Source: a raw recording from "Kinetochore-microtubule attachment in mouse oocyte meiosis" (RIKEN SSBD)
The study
The authors examine how the stability of kinetochore-microtubule attachments is regulated in space and time during meiosis I in mouse oocytes, considering Aurora B/C kinase, the phosphatase PP2A-B56, BubR1, Cdk1 and bivalent stretching.

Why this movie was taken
It is one of a set of live oocytes expressing mNeonGreen-Nsl1, PP2A-B56ε-mNeonGreen or PP2A-B56ε-mNeonGreen-Nsl1; which one this oocyte had is not recorded (the file name lists only the first and third). Nsl1 is a kinetochore protein, so the triple fusion was presumably made to place the phosphatase at kinetochores; this is inferred from its design. Left panel: confocal fluorescence, maximum projection of 17 planes 1.5 µm apart, so depth is lost; green is the fusion, magenta is H2B-mCherry (chromosomes). Right panel: transmitted light, middle plane only. Field 30 µm, 0.068 µm per pixel; 150 frames about 5 min apart, 0 to 744.5 min. The stage at the first frame is not recorded. Whole-field jumps are probably microscope re-centring. Images are smoothed, gamma 0.8, with fixed contrast per channel for this movie, so a weak channel may show mostly background; bleaching is uncorrected.

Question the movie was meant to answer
Where is the green fusion over time, and how do the chromosomes behave and meiosis proceed in an oocyte expressing it?

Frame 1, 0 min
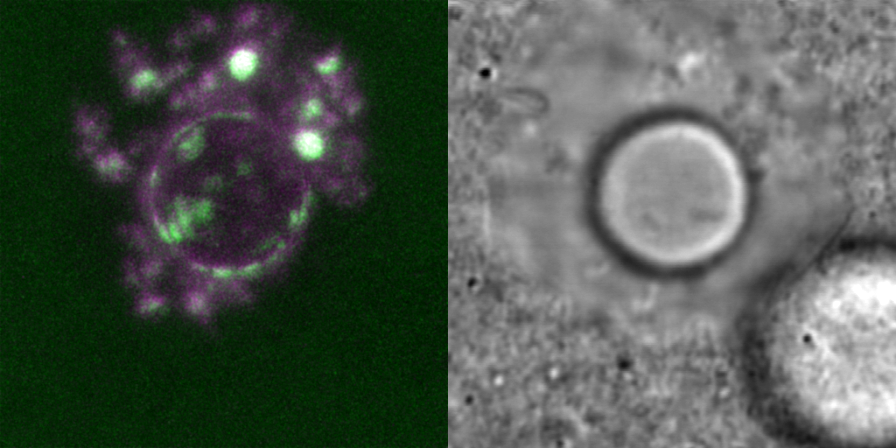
This is a fully grown mouse oocyte in prophase I arrest, its nucleus (the germinal vesicle) still intact. In transmitted light, smooth nucleoplasm separates a large, round nucleolus, about 10 µm across, from the granular cytoplasm. H2B-mCherry outlines the nucleolus as a shell, with more chromatin in clumps through the surrounding nucleoplasm. A chromatin rim like this is typical of the "surrounded nucleolus" state, common in oocytes competent to resume meiosis.

On resumption, Cdk1 activity rises, the envelope breaks down and 20 bivalents condense. Their kinetochores then capture spindle microtubules. In other work, Aurora B/C destabilises attachments, while PP2A-B56, recruited through BubR1, opposes it as bivalents come under stretch. If this oocyte carries the triple fusion, the test is whether phosphatase placed at kinetochores changes attachment and division; with mNeonGreen-Nsl1 alone, it is a control.

The fusion is already concentrated on chromatin: in patches along the nucleolar rim, in a cluster over the nucleolus in projection, and in two very bright bodies about 2 µm wide in the nucleoplasm. The patches are probably clustered centromeres, which often gather at the nucleolus at this stage. The bright bodies also carry H2B signal and could be chromocentres, though accumulations of overexpressed protein are possible. No individual kinetochore pairs can be resolved yet.

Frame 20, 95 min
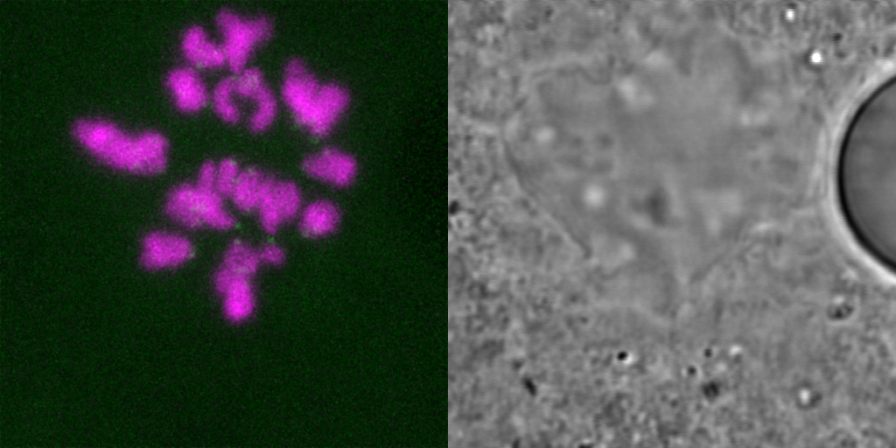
The oocyte has resumed meiosis: its germinal vesicle broke down between 55 and 65 min, and the chromatin has become separate bivalents. The nucleus and nucleolus were still intact at 55 min; by 60 min the nucleolus looks smaller and the chromatin has opened into threads, and by 65 min the nucleolus has gone and the chromatin has collapsed into clumps. This abrupt switch is expected when rising Cdk1 activity disassembles the lamina and nucleolus and drives condensin loading. H2B-mCherry brightens as the chromatin compacts, and by 95 min some bivalents stand apart, one open like a ring, as when crossovers join both arms.

The fusion starts to leave its bright nuclear bodies and rim patches before the nucleolus goes: its mean signal on chromatin falls by about two-thirds between 55 and 60 min, rises briefly as the chromatin collapses, then drops to faint dots by about 80 min. The envelope has therefore probably become leaky by 60 min, letting nuclear protein dilute into the cytoplasm. Most of that early signal was not stable kinetochore binding, which favours accumulations of nuclear protein gathered at heterochromatin. The dots that remain at bivalent edges are probably kinetochores.

The bivalents are still scattered in a granule-poor zone with a ragged border, and no metaphase plate has formed.

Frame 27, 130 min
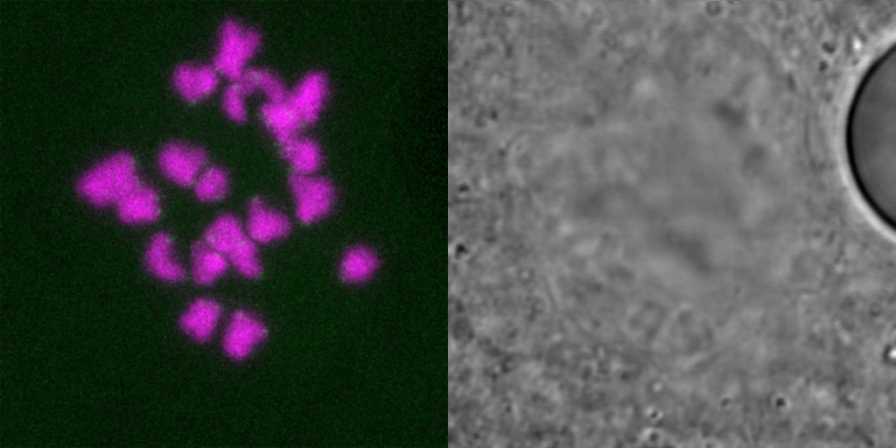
The oocyte is in early prometaphase I: its bivalents are moving individually but not yet gathering on a plate. Over 35 min the central cluster loosens, several bivalents line up along one side of a chromatin-free gap, and one moves a few micrometres outward and stands alone. The ring-shaped bivalent alternates between closed and open outlines, as expected if it is turning under the projection. These slow, differing movements suggest local pushing and pulling. In other mouse oocyte work, microtubules grow from many organising centres after envelope breakdown, and chromosomes move to the surface of the forming spindle. That could explain the gap, but no spindle is visible here.

Faint fusion dots persist at many bivalent edges, fitting kinetochores, but paired sister centromeres cannot be followed, so attachment and stretch cannot be judged.

The ragged border of the granule-poor zone fades by 130 min, probably as surrounding membranes and organelles disperse inward, although a focus shift could contribute.

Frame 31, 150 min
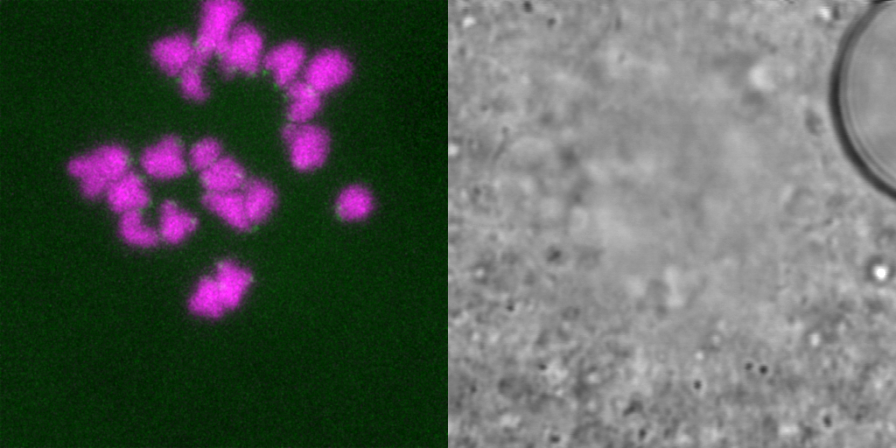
The bivalents are still in prometaphase I but are becoming more ordered, arranging themselves around a shared chromatin-free space. Bivalents above the gap move outward by roughly 1–2 µm and spread from an overlapping mass into a chain, so the gap becomes rounder and more open. Below it, one bivalent leaves a cluster to sit beside a crescent-shaped neighbour, while another joins the bivalents it left. These rearrangements take 5–10 min and go beyond whole-field drift.

This supports the earlier idea of a growing microtubule mass pushing chromosomes onto its surface. In other mouse oocyte studies, such an arrangement precedes a belt around the elongating spindle. Here depth is lost and microtubules are unlabelled, so a belt remains a guess. The outlying bivalent has not been drawn in.

Fusion dots show a little more clearly at bivalent edges, including repeatedly on the outlier's side facing the group, as expected for kinetochores. They remain too weak to reveal attachment or stretch.

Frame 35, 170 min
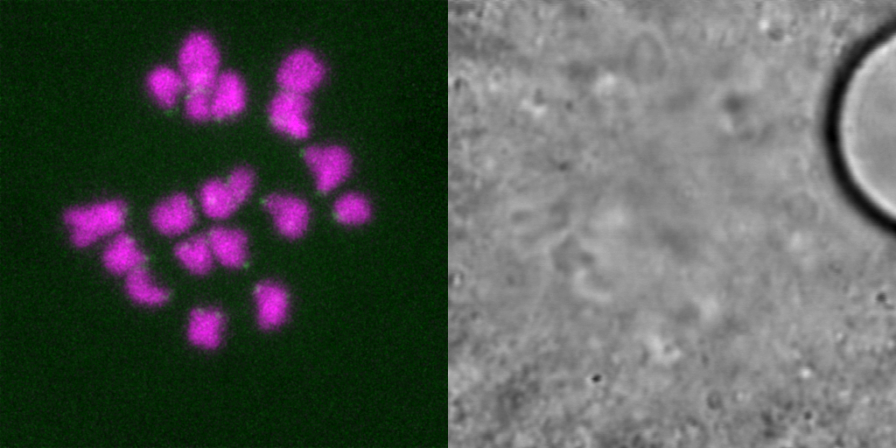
The oocyte remains in prometaphase I, but its bivalents are separating from one another and some centromeres now look pulled. The overlapping lower pair parts by 155 min and drifts to over 4 µm apart, while the compact group below the main gap loosens into individual bivalents by 165 min. One moves outward, and another regroups with the bivalent that had sat beside the crescent. A bivalent from the far side of the gap approaches the outlier. This mixed movement fits continuing microtubule pushing and pulling, without congression to a plate.

Several bivalents taper to points, and some of the points carry a fusion dot. One bivalent near the outlier has dots at two separate corners by 170 min, possibly its two kinetochores. This strengthens the kinetochore reading of the faint dots and suggests that force is reaching some centromeres, probably through early microtubule contacts. It does not show stable bi-orientation, since the partner dots cannot be paired reliably and bivalents may also be turning in the projection.

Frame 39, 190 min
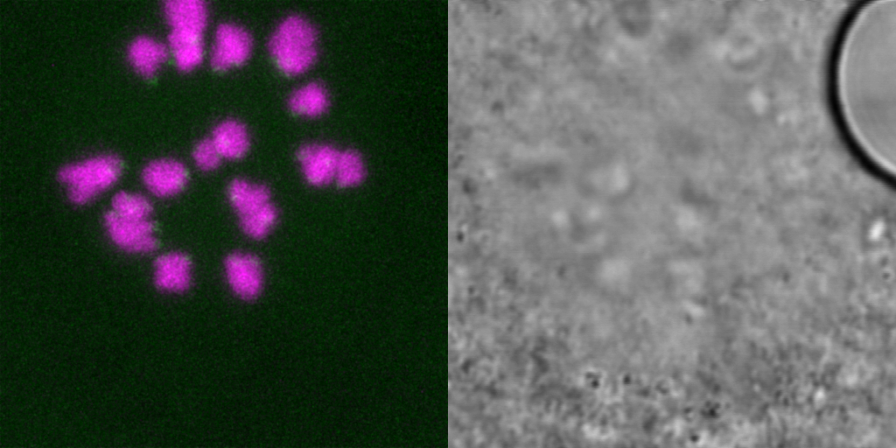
The oocyte is still in prometaphase I, but its central bivalents have moved apart and cleared a second chromatin-free space. From 170 to 180 min, one bivalent from the compact group moves a few micrometres to join the crescent-shaped one, while another meets its neighbour on the opposite side. By 190 min, a loose ring of bivalents surrounds a space roughly 5 µm wide. Such coordinated displacement probably reflects microtubules pushing chromosomes outward, though bivalents at different depths could also produce a ring in projection. With the first gap still open, the spindle may have several microtubule foci or one irregular mass.

Fusion dots often lie on the sides facing these spaces. One stays just off the chromatin tip of a bivalent bordering the first gap from 175 to 190 min, as expected for a centromere pulled inward. This supports microtubule contact, not stable bi-orientation.

The outlier now overlaps its neighbour in projection, but still lies at the margin, and no plate has formed.

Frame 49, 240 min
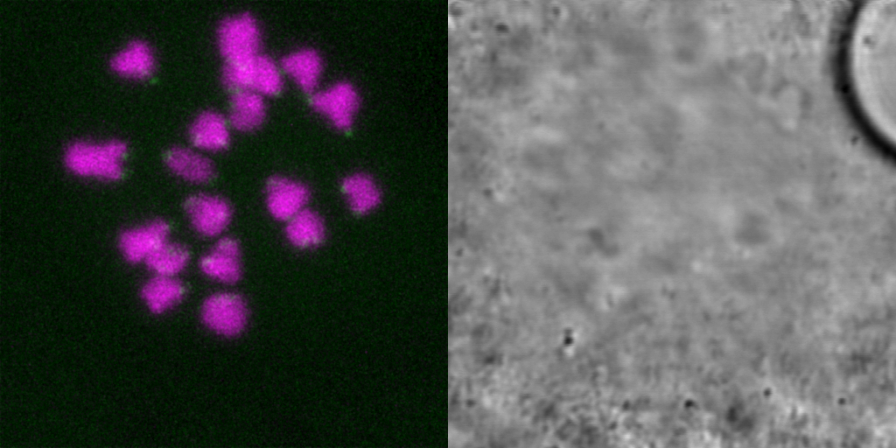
The oocyte remains in prometaphase I, and its bivalents are still changing neighbours rather than congressing. The ring seen at 190 min lasts only briefly: by 200–205 min one of its bivalents has crossed toward the central pair, and by 240 min others have narrowed the space. That weakens my case for a separate microtubule focus there. The upper bivalents spread around the first gap, others pass into it, and the right-hand marginal pair separates. Some move about 3–4 µm in 10 min, more than whole-field drift, so active transport along or by microtubules is likely.

Kinetochores are easier to recognise. The upper-left bivalent keeps a fusion dot just beyond its inward tip from 200 to 240 min, and the cross-shaped marginal bivalent holds two on its inward side, suggesting sustained inward pull. A central bivalent, dim probably because it lies near the stack's depth limit, elongates by 240 min with faint dots at both ends. This is a candidate for tension across homologues, but not proof of stable bi-orientation.

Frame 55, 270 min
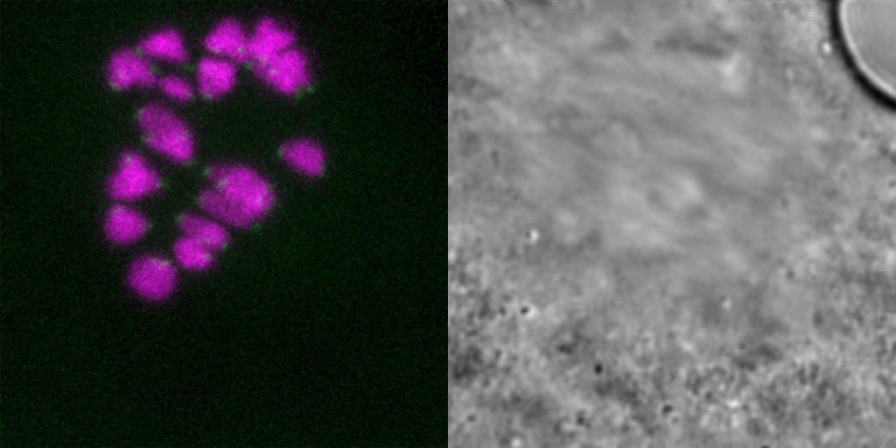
The oocyte is still in prometaphase I, but bivalents are now sharing a common orientation as a bipolar spindle probably takes shape. The central bivalent that looked stretched at 240 min keeps its slant, often with a fusion dot near each end. It is joined in projection by a second by 265 min, and by 270 min several dim bivalents near the centre lie roughly parallel. In transmitted light, the granule-poor zone develops fine streaks along a similar diagonal, plausibly spindle fibres. This strengthens the case for tension across homologues, although stability cannot be judged.

The group also narrows from about 21 to 15 µm across. From 250 to 260 min the right-hand pair joins the central bivalents, and the cross-shaped bivalent moves inward, its two dots still facing the centre. Both kinetochores may therefore be pulled toward the same side. This is the first sustained inward gathering, but one bivalent still lies about 5 µm to the right, open spaces remain, and there is no plate.

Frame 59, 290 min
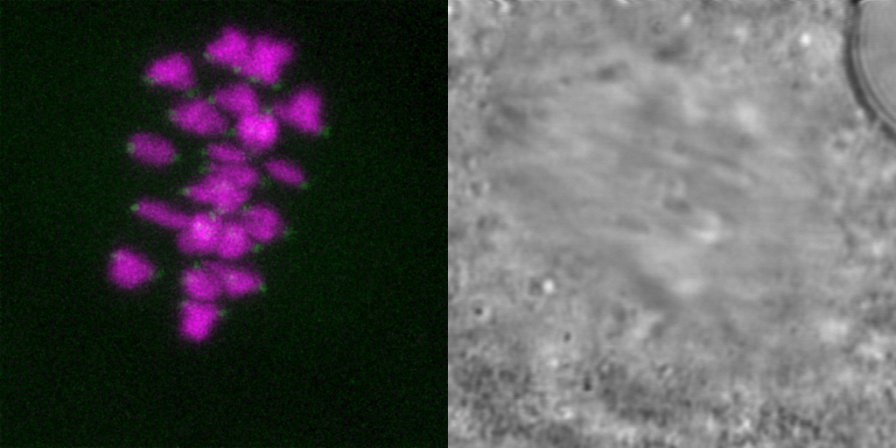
The oocyte is in late prometaphase I, and its bivalents are congressing into a broad band as bipolar forces take hold. Bivalents from both flanks close the open spaces by about 280 min, and the lowest one moves inward to join the band by 285 min. The band runs roughly across the spindle-like streaks in the granule-poor zone, while many bivalents lie along them, as expected for a forming plate seen near edge-on.

Several bivalents now carry fusion dots at opposite ends along this shared axis. One narrow bivalent projects from the band by 290 min, with a dot at its outer tip. Together these make tension across homologues, and bi-orientation of some bivalents, more likely than before, though the dots cannot show whether attachments are stable.

Alignment is incomplete: one bivalent remains to one side, a few micrometres from the band, with a dot facing it. It may still be mono-oriented or changing attachments, so this is not yet a tight metaphase plate.

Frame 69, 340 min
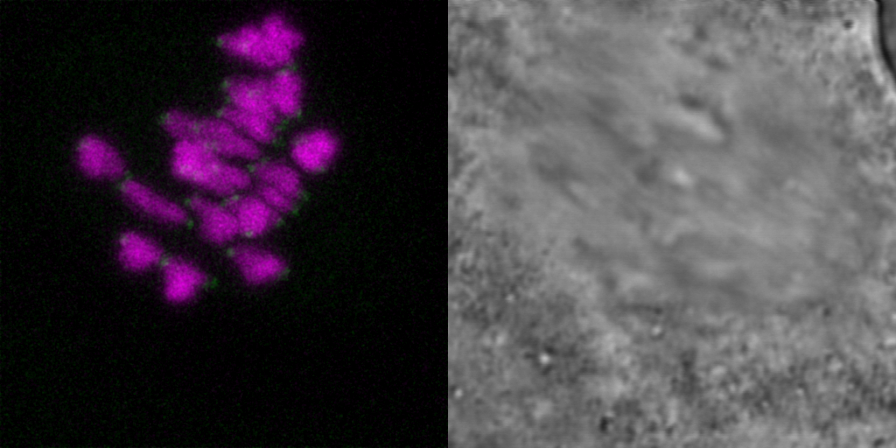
The oocyte remains in prometaphase I: its spindle is probably bipolar, but bivalents still leave the equator, so the congression I described at 290 min did not consolidate. By 300 min one bivalent stands well to the right, and by 305 min it is about 9 µm from the band's centre. It has probably come back to the band's edge by 325 min. On the other side, a bivalent climbs past the narrow, stretched one and lies beyond it by 325 min. Such excursions fit unbalanced poleward pulling, with attachments being lost or exchanged, though changes in attachment cannot be seen.

The narrow bivalent behaves differently. It separates from the band by 300 min, yet stays about 4–5 µm long with a fusion dot at each end through 340 min. It is probably bi-oriented and under tension while off the equator, so stretch and alignment are separable here.

Its axis holds steady until about 325 min and then tilts by roughly 10° by 340 min, with neighbouring bivalents and the spindle-like streaks lying along a similar slant. This suggests that the whole spindle is starting to rotate.

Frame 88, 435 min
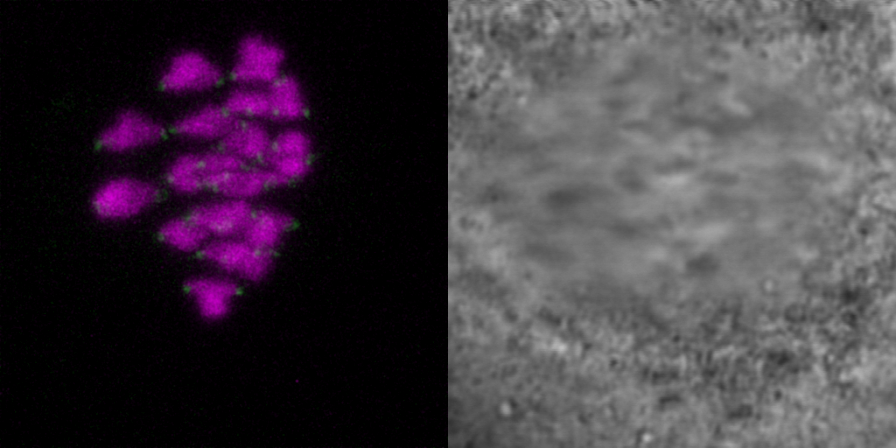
The spindle now organises almost all bivalents along one shared axis, and most have probably become bi-oriented, although they still have not formed a tight plate. The granule-poor zone becomes lens-shaped, with streaks along its length, while the narrow bivalent and its neighbours turn about 30° by 390–405 min, so the spindle has probably rotated further. The right-hand outlier is no longer separate by 370 min, leaving a straighter edge on that side.

Fusion dots now mark opposite ends of many bivalents, as expected for homologous kinetochores pulled toward opposite poles. The dots stand out partly because diffuse fusion signal in the cytoplasm, fading since about 175 min, reaches the display floor by about 375–400 min. Dilution cannot explain a loss this long after nuclear breakdown; degradation, bleaching or a deeper imaging plane could. The fusion at kinetochores is kept or renewed meanwhile.

The narrow bivalent keeps its stretch as it returns to the band by 405 min. Two bivalents still lie to one side, 7–8 µm from the band's centre, at 435 min. The upper has dots about 4 µm apart from 405 min; the lower has a clear inner dot and a fainter outer one. Both are probably under tension, so end-on attachment alone is not centring them. Attachments stabilised before alignment could explain this, as could weak centring forces. No homologues have separated.

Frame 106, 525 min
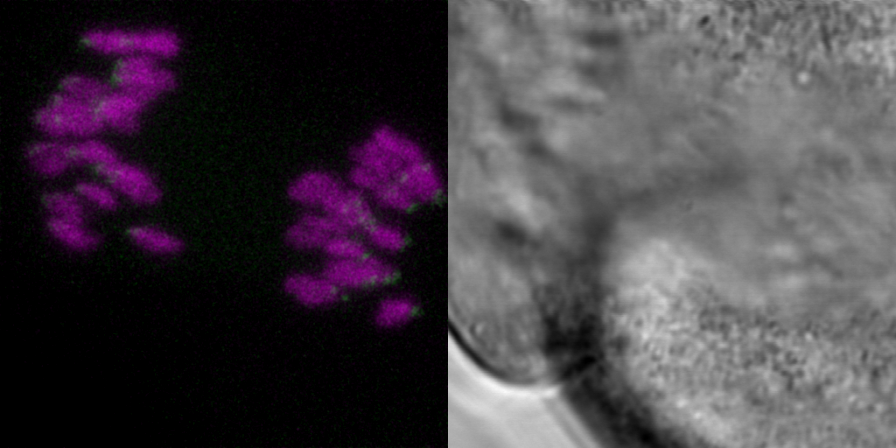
The oocyte has entered anaphase I: bivalents are still whole at 515 min, have begun to split into homologues at 520 min, and by 525 min form two chromosome sets about 18 µm apart. No bridge joins them, and no chromosome is stranded midway, though one in the cortical set trails its neighbours by about 5 µm. Such synchronous release fits separase cleaving arm cohesin once APC/C lowers securin and cyclin B. Weak fusion dots often mark the poleward sides, with arms trailing, as expected when kinetochores lead. A deep furrow is cutting off the cortical end, so first polar body extrusion is under way.

From 435 to 510 min the two off-centre bivalents rejoin the band, but others stray. At 510 min the lowest two are still staggered by about 7 µm along the axis, yet each has dots roughly 4 µm apart at opposite ends. Bi-orientation with tension therefore probably satisfied the checkpoint without a tight plate; in other mouse oocytes, too, a few misaligned bivalents do not stop the first division [PMC3898714]. The cell edge also came closer to the chromosomes beforehand, suggesting spindle migration.

Roughly 7.5 h from envelope breakdown to anaphase argues against a strong meiotic block by this fusion, although segregation accuracy cannot be counted.

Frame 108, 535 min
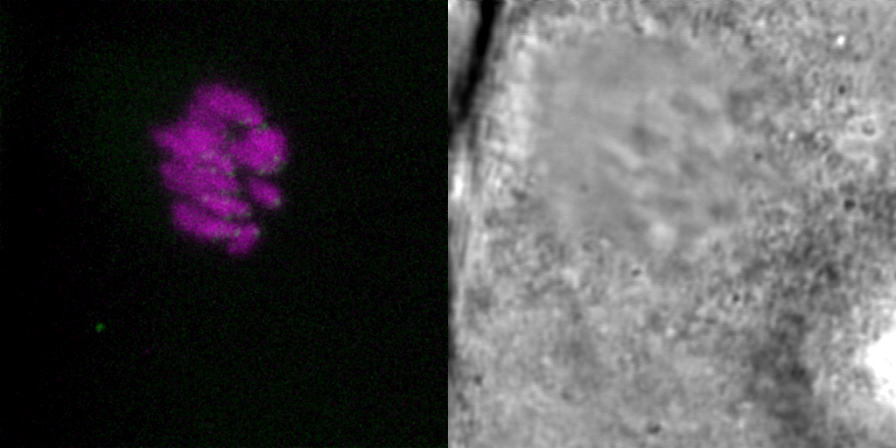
The oocyte is moving from anaphase I towards telophase I, gathering its retained chromosomes as cytokinesis separates it from the first polar body. The retained set narrows from about 13 to 11.5 µm across. Its isolated lowest chromosome is still apart at 530 min but touches the group by 535 min. Poleward forces converging at the spindle pole probably draw the chromosomes together, though some overlap may come from rotation in projection. Weak fusion dots persist among them, many toward the pole, so some fusion remains at probable kinetochores after homologues separate.

By 530 min a continuous membrane edge lies between the oocyte and polar body, replacing the partial furrow of 525 min. Abscission cannot be judged from one plane. Smooth cytoplasm between this edge and the chromosomes is probably the spindle midzone.

The polar body set leaves the field with re-centring, so its fate cannot be followed here. In other mouse oocytes, chromosomes stay condensed and proceed directly to meiosis II.

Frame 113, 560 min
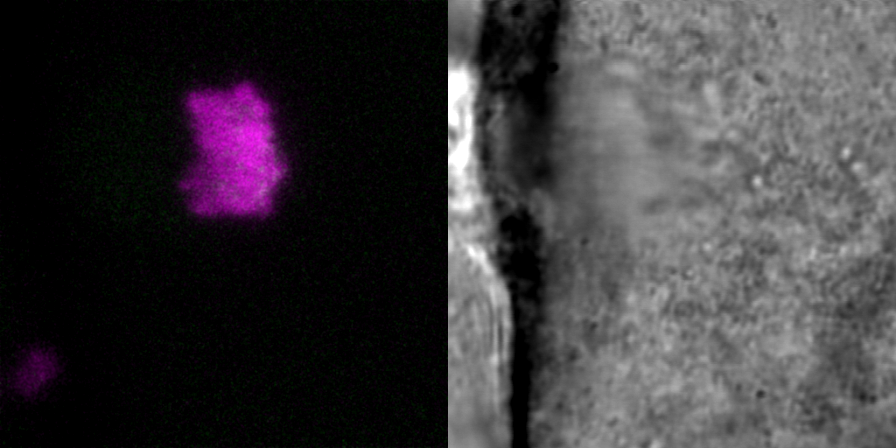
The oocyte is in telophase I, packing its retained chromosomes into one compact mass near the cortex. The set shrinks from about 11.5 by 9 µm to 9 by 7 µm, and individual outlines merge. Until 550 min the lowest chromosome still trails an arm toward the cortex; by 555 min it has drawn in. Probably microtubules converging at the pole, and chromosomes adhering to one another, bundle the set. No smooth nuclear outline forms and chromatin stays condensed, as expected if the oocyte is heading directly for meiosis II.

Streaks run from the chromosomes to the cortex at 545–550 min, supporting the midzone reading, then fade by 560 min, perhaps as it disassembles or tilts out of the plane. Weak fusion signal persists mostly in the poleward half, but overlap now hides single kinetochores.

A dim, small H2B mass appears beyond the oocyte edge by 560 min, possibly part of the polar body's chromosomes returning to view. Its full set cannot be assessed.

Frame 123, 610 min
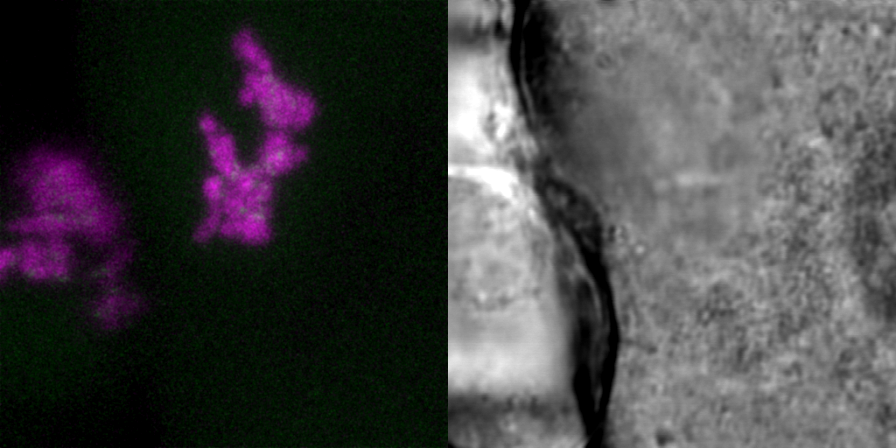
The oocyte is moving from telophase I into early prometaphase II without rebuilding a nucleus. Its chromosomes stay packed until about 585 min, narrowing to roughly 6 µm across, then the set lengthens by 595 min and loosens. By 610 min it is an open, branched group about 14 µm long, with some chromosomes jutting out individually. This probably reflects loss of the adhesion that bundled them, and new microtubules pushing and pulling as cyclin B-Cdk1 rises again. The granule-poor zone around them broadens, consistent with a meiosis II spindle assembling, but no bipolar form is clear.

Faint fusion dots reappear as overlap falls, so some fusion probably stays at kinetochores. Diffuse fusion signal also rises in the oocyte cytoplasm, perhaps from new translation, though a change in imaged depth could contribute.

The dim H2B mass at 560 min was indeed polar body chromatin: its chromosomes return to view condensed, some separately by 600 min. They too have not decondensed.

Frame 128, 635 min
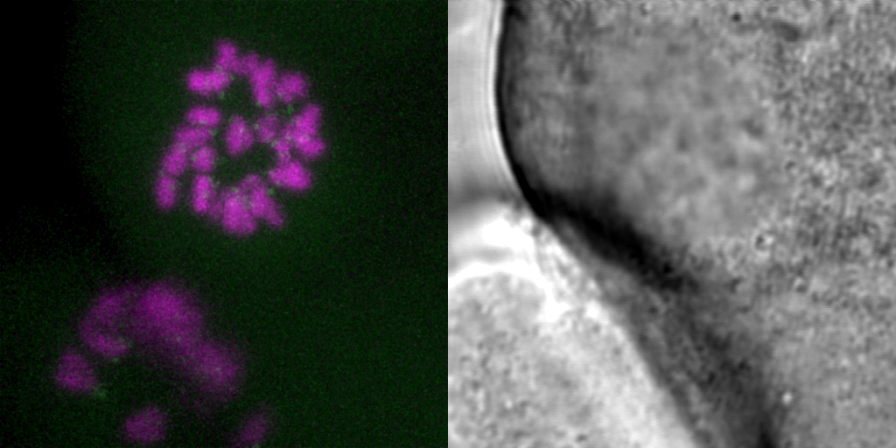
The oocyte is in prometaphase II, and its retained chromosomes resolve from the branched group into individual dyads, pairs of sister chromatids still joined. Many stand apart by 620 min, gaps open among them by 630 min, and by 635 min they form a loose ring about 11–13 µm across, with a few inside. Roughly 20 bodies can be made out, as expected after homologue separation, though overlap prevents a reliable count.

Many fusion dots lie on the ring's inner side, with arms pointing outward. This suggests that centromeres contact a central microtubule mass while arms are pushed out, and shows that the fusion persists at probable kinetochores in meiosis II. The granule-poor zone is rounded and lacks streaks, so a spindle may be seen nearly end-on. The oocyte–polar body boundary also turns, so rolling could have revealed the ring rather than dyads all moving into it.

The polar body's chromosomes stay condensed but scatter more widely, some with fusion dots, with no ordered array visible.

